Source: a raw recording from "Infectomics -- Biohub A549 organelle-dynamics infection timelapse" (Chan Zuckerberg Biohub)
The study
Live human A549 lung adenocarcinoma cells carrying fluorescent reporters are imaged in 3D over time on Mantis, a combined label-free and light-sheet microscope, under three conditions: uninfected, Dengue virus (MOI 5) and Zika virus (MOI 5). With this marker, 81 fields were filmed per condition, one well each.

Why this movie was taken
It is one field of the Dengue well, part of a systematic collection and not chosen for what it shows; it may be uneventful. Left panel: fluorescence, green = CAAX-mScarlet (plasma membrane), magenta = H2B-IFP (nucleus). Right panel: label-free phase of the same field, a single plane. 11 frames, 120 min apart, from 5 h to 25 h after infection (taking the archive's 'hours post perturbation' as the first frame); 0.260 µm per pixel. No channel reports which cells are infected. Fluorescence is a projection that may not span the cells' whole depth, shown at gamma 0.7 with fixed contrast; the brightest parts can saturate. Bleaching, drift and focus are uncorrected. Fields of one well can overlap, so they are not independent replicates.

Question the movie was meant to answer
Do the shape, membrane, nuclei, number or behaviour of cells exposed to Dengue virus change over this period, and if so how, compared with uninfected cells?

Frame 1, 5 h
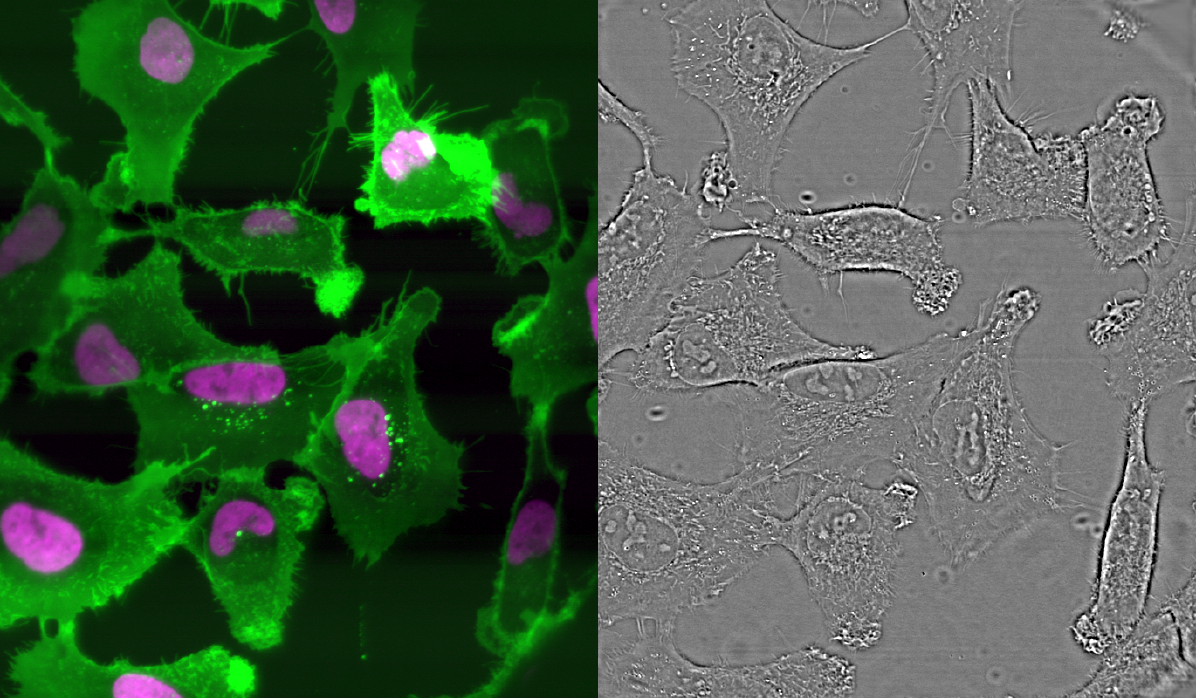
These A549 cells are lung adenocarcinoma cells that adhere, crawl and divide on the substrate. CAAX-mScarlet is a lipid-anchored reporter on the inner face of the plasma membrane and on some internal membranes, while H2B-IFP marks chromatin. In other work, Dengue virus enters by endocytosis, fuses from endosomes and replicates on remodelled ER, with progeny typically released from roughly half a day onward. The movie therefore asks whether that hidden programme alters cell shape, membrane, nuclei or survival. MOI 5 makes infection of many cells plausible, but no marker shows which.

At 5 h the cells look viable and subconfluent. They are spread or elongated, joined by thin contacts, with smooth-edged interphase nuclei, nucleoli visible in phase, and no mitotic figures. Filopodia and probable retraction fibres fringe their edges, and several cells carry a membrane-rich, granular knob at one end, probably folded ruffles on a motile cell. Two central cells hold CAAX-positive puncta beside the nucleus, probably endosomes or lysosomes; they could be ordinary membrane traffic and are not evidence of virus. One cell's indented nucleus cups a small CAAX spot, perhaps the Golgi–centrosome region. The exceptionally bright cell most simply expresses more reporter. Nothing yet is specific to infection.

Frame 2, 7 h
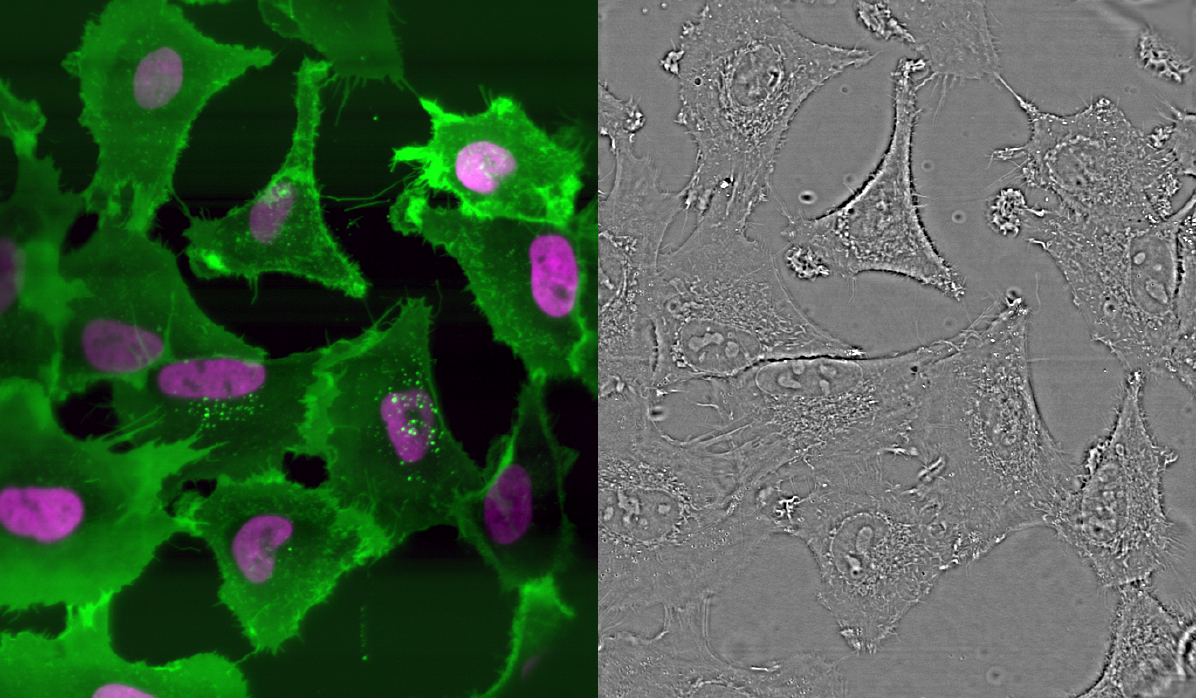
The cells are mainly crawling and re-spreading, as healthy A549 cells do. The bright cell has moved away from its former site, probably leaving the thin retraction fibres that now trail there, and its saturated lobe has flattened into ordinary membrane. A cell from the right edge has moved into the field with its ruffled knob ahead, supporting the idea that these knobs mark a protruding front. The elongated cell below the upper-left one is now triangular with a long process, and its knob lies at the opposite end, so it has probably repolarised. The central cells and the one with the indented nucleus have spread into broader contact.

CAAX-positive puncta persist in the same two central cells. In one they now overlap the nucleus in projection, most likely lying above or below it as the cell and its endolysosomes rearrange. I see no mitosis, nuclear fragmentation or clear death; the neighbour with the bilobed nucleus can no longer be followed confidently. Nothing here requires an infection effect.

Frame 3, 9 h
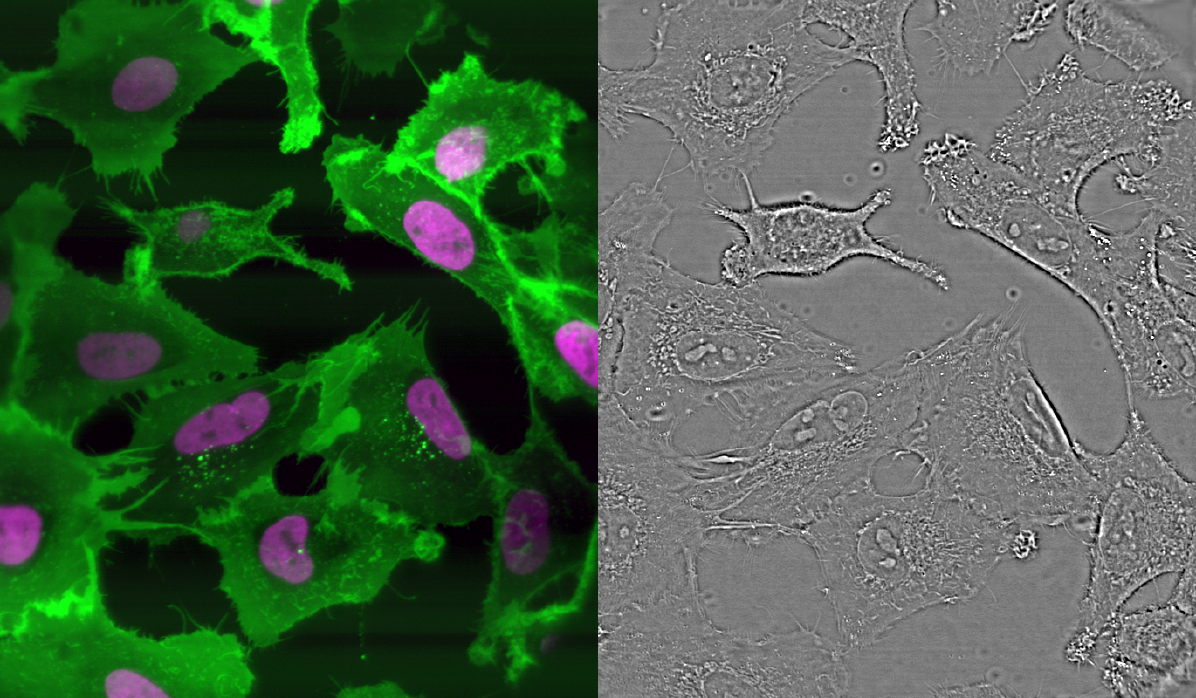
The cells are still crawling vigorously, and two of them now support reading the granular knobs as leading ends. The cell at the right has most simply advanced into the open space, its nucleus moving about 30 µm behind the ruffled end, while another nucleus appears near the edge behind it. The formerly triangular cell has shifted about 20 µm toward its knob, withdrawn its long upper process and drawn out two thin extensions on the opposite side, probably slower-detaching adhesions. Its body has also contracted and thickened, with a strong phase halo, and its H2B-IFP signal has fallen to roughly a quarter, most simply because part of the nucleus now lies outside the projected depth. A strongly CAAX-positive, ruffle-tipped process also enters from above.

In the right-hand central cell, the puncta now lie mostly beside the elongated nucleus, supporting the earlier idea that they only overlapped it in projection. Its neighbour's nucleus has become creased and lobed, probably through mechanical deformation, though infection cannot be excluded. The CAAX spot persists in the other cell's nuclear notch. I see no mitosis or clear death, and nothing specific to Dengue.

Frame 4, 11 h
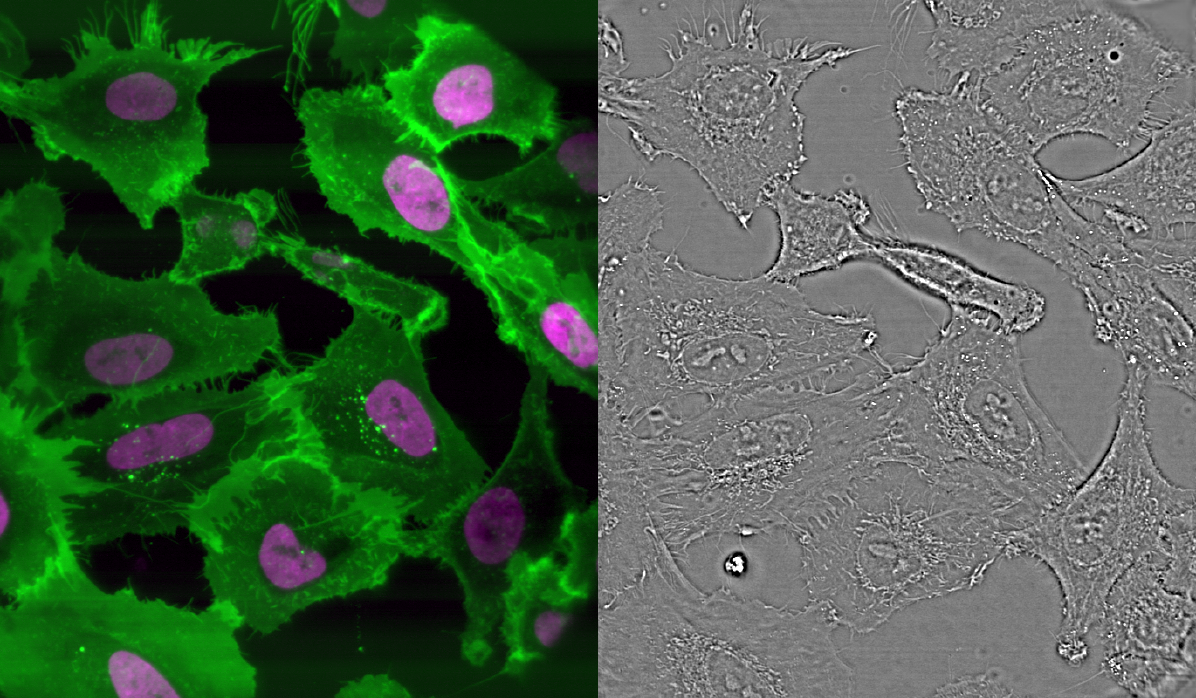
The dim, two-tailed cell has been replaced by two bodies joined by a narrow neck, most simply because it divided between frames and the daughters are already re-spreading. The rounding and chromosome segregation were not seen, however, and H2B-IFP looks irregular: two faint bodies in the compact half, and one elongated body, perhaps with a fragment, in the other. Both halves are still thick in phase, and together they show less than half the H2B signal the cell had at 7 h, so much of the chromatin probably lies outside the projected depth and these pieces need not be separate nuclei. A faulty division, or one stretched cell with a fragmented nucleus, remains possible, and neither would be specific to Dengue. The elongated half now ends in a ruffle where one of the thin extensions lay.

Elsewhere migration continues. The upper-left cell has pulled in its upper edge, leaving long probable retraction fibres, and the upper-right cell has flattened its ruffled tip into a broad lamella as its nucleus follows. The creased central nucleus has smoothed, favouring reversible mechanical deformation. Perinuclear CAAX puncta persist in the central cells, without clear spread to their neighbours.

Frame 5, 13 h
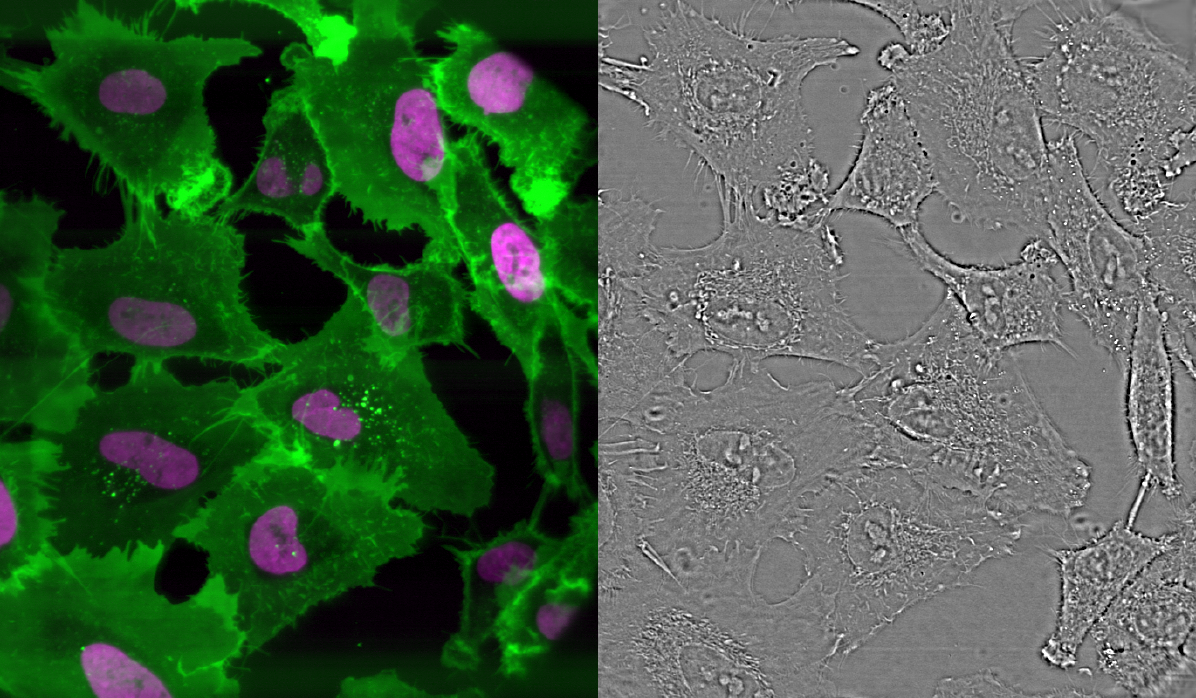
The two-tailed cell now looks to have divided: its compact half has become a triangular cell and its elongated half a separate, spread cell with a single larger, smooth nucleus. This makes one stretched cell with a fragmented nucleus much less likely. The triangular daughter shows two unequal H2B bodies with CAAX puncta between them. A deeply cleft nucleus not yet flattened into the projected depth, split reassembly after mitosis and chromosome missegregation are all possible, and Dengue need not be the cause.

A second division most likely occurred at lower right. Two smaller cells, with nuclei of about 110 and 135 µm², occupy the territory of one cell whose nucleus measured about 245 µm² at 11 h, and a thin, straight bridge joins them, as expected of a cytokinetic remnant. Mitosis itself fell between frames, and an incoming neighbour is a weaker alternative.

The upper-left and upper-right cells have gathered membrane into strongly CAAX-positive ruffles, probably at shifting fronts. In the right-hand central cell, the nucleus is now notched and its puncta lie on the opposite side, suggesting nuclear rotation or organelle repositioning. Neither clear death nor a field-wide infection effect is visible.

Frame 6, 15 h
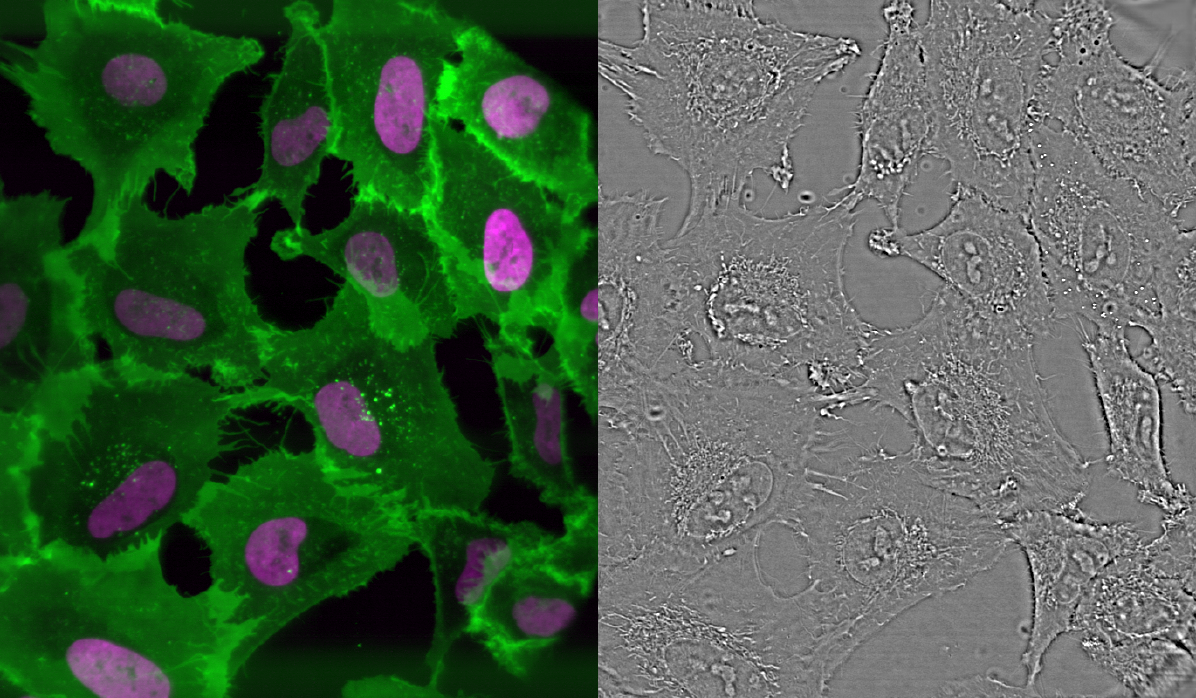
The triangular daughter's two H2B bodies now appear as one bean-shaped nucleus with a shallow cleft. This favours a deeply lobed nucleus filling out and flattening after mitosis, although two nuclei overlapping in projection could look similar. Both presumed sisters are spreading as interphase cells: this one has elongated upward, while the other has a smooth nucleus with clear nucleoli and a broad lamella apparently overlapping its puncta-bearing neighbour. They still meet at a thin tail and a ruffled knob. The lower-right pair's straight bridge is no longer visible, probably after abscission, and their nuclei have enlarged as they spread.

The upper-left and upper-right cells have largely dispersed their ruffles, supporting transient protrusive activity, and the upper-right cells have packed together along CAAX-rich, probably overlapping borders. A gap between the central cells is crossed by probable retraction fibres. The right-hand central cell's nucleus has lost most of its notch, while the left-hand cell's puncta now lie above its nucleus, again consistent with organelle and nuclear repositioning. I see no death, widespread rounding or new field-wide vacuolation suggesting Dengue damage.

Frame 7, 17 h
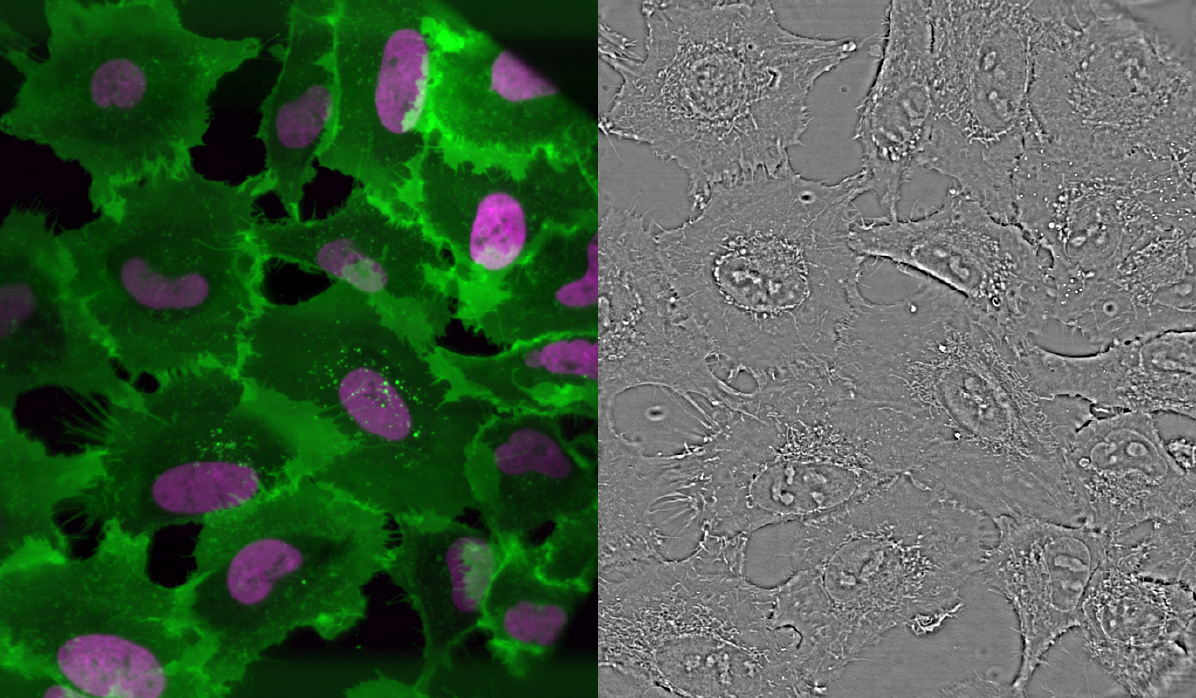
The cells are closing gaps by crawling and sliding thin margins over or under one another, rather than retracting or rounding up. The left-hand puncta-bearing cell has moved toward its central neighbour, its nucleus advancing about 20 µm and turning. Probable retraction fibres span the new gap behind it, while CAAX-rich lamella, most likely its own, overlaps the neighbour where the earlier gap lay. In the upper-right cluster, CAAX-bright lamellae now cross parts of two nuclei in projection, supporting the overlap suspected at 15 h.

The presumed sister with the ruffled knob has resorbed it into a taut, concave edge. The other sister's nucleus remains a single body with a shallow but persistent cleft, so its lobed shape is lasting rather than a brief stage of reassembly.

The right-hand puncta-bearing cell's nucleus is now smooth, with puncta over and around it, whereas the middle-left nucleus has curved. At the right, one nucleus looks lobed and another carries a small rounded H2B protrusion. Such changes fit mechanical deformation or an old chromosome error, without excluding infection. I see no mitosis, death or field-wide Dengue effect.

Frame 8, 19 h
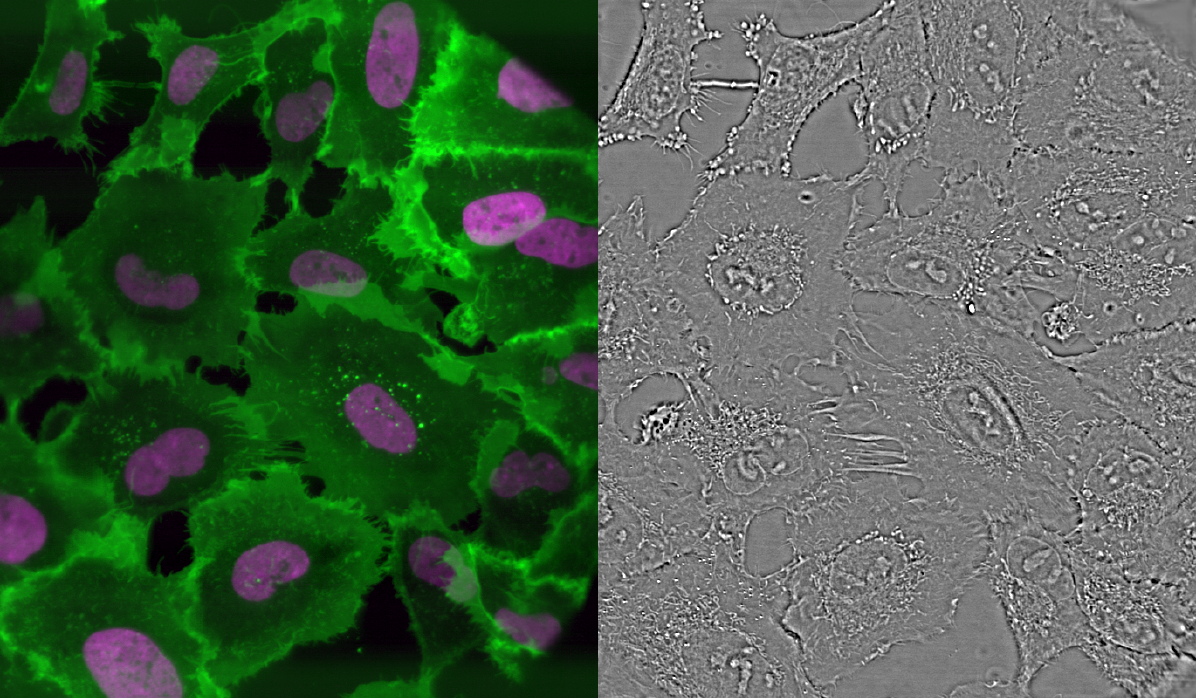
The upper-left cell most likely divided between frames, the clearest division so far. Two smaller cells, each with a smaller oval nucleus, replace it, and in phase a thin, straight bridge, probably the cytokinetic remnant, still joins their blebby, ruffled margins. Mitosis itself was not caught, but at least this cell could still cycle in the Dengue well.

The left-hand puncta-bearing cell has reversed. Its lamella has pulled off its neighbour, leaving parallel retraction fibres, while its nucleus has moved back about 10 µm and folded into two lobes. Other nuclei are also lobed, and the upper presumed sister keeps its cleft. At the right edge, a dim protrusion beside one nucleus now appears as a separate small H2B body, possibly a micronucleus or a bleb linked out of plane. Crowding, chromosome errors or infection could contribute.

A compact, tethered CAAX-rich knob without H2B is probably retracted membrane; debris remains possible. I see no clear death.

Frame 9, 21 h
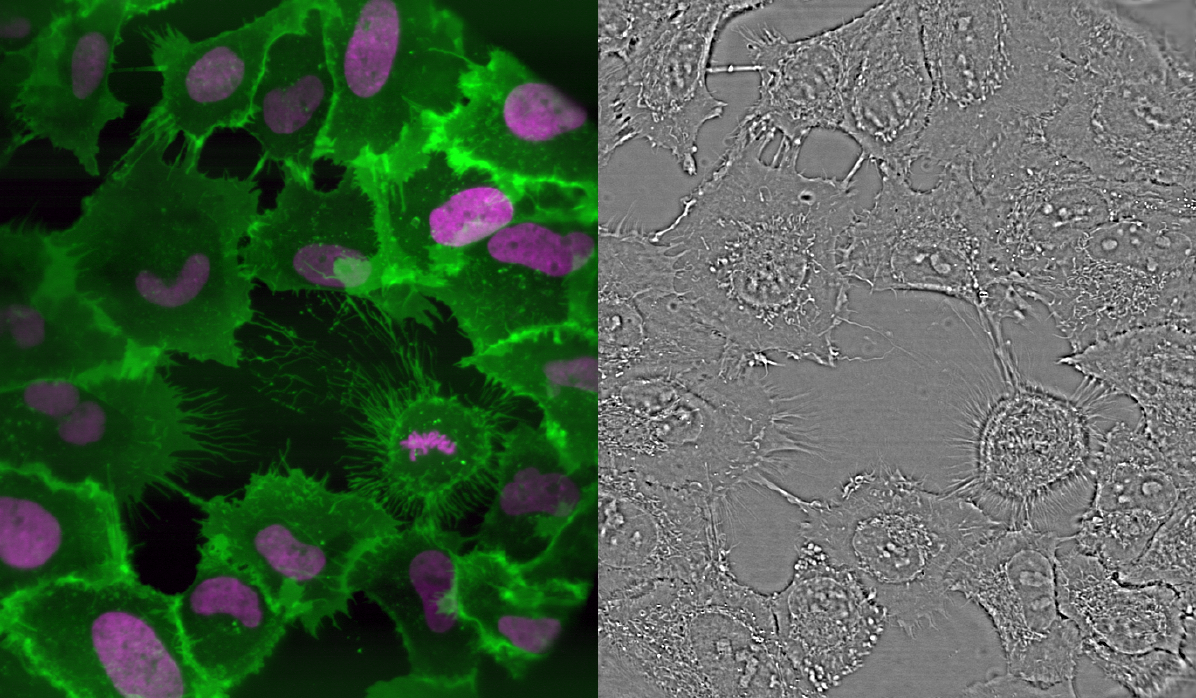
The right-hand puncta-bearing cell has entered mitosis, the first caught directly here. Its H2B-labelled chromatin has condensed into a ragged band about 15 µm long, most likely late prometaphase or early metaphase with congression unfinished. Actomyosin contraction and loosened adhesions probably drew in its broad lamella, opening the central gap and leaving CAAX-labelled retraction fibres over its former footprint. In other cells, such fibres anchor the rounded body and help orient the spindle. CAAX puncta remain around the chromosomes, so they did not prevent mitotic entry, though its infection status is unknown.

The cell with the notched nucleus, followed since 5 h, most likely divided too, between frames. Two adjoining cells now share its former area, one of them strongly blebbed at its free margin as re-spreading daughters often are, and two nuclei of about 170 µm² replace one of about 227 µm². Both nuclei are bent, so the notch may recur in daughters through how the nucleus is shaped around nearby structures.

The left-hand puncta-bearing cell retreated further, trailing retraction fibres. Its H2B is dimmer and appears as two apposed bodies, either deep lobes or overlapping nuclei, and its puncta are no longer distinct.

The upper-left daughters keep their thin bridge, supporting a cytokinetic remnant. I see no clear death.

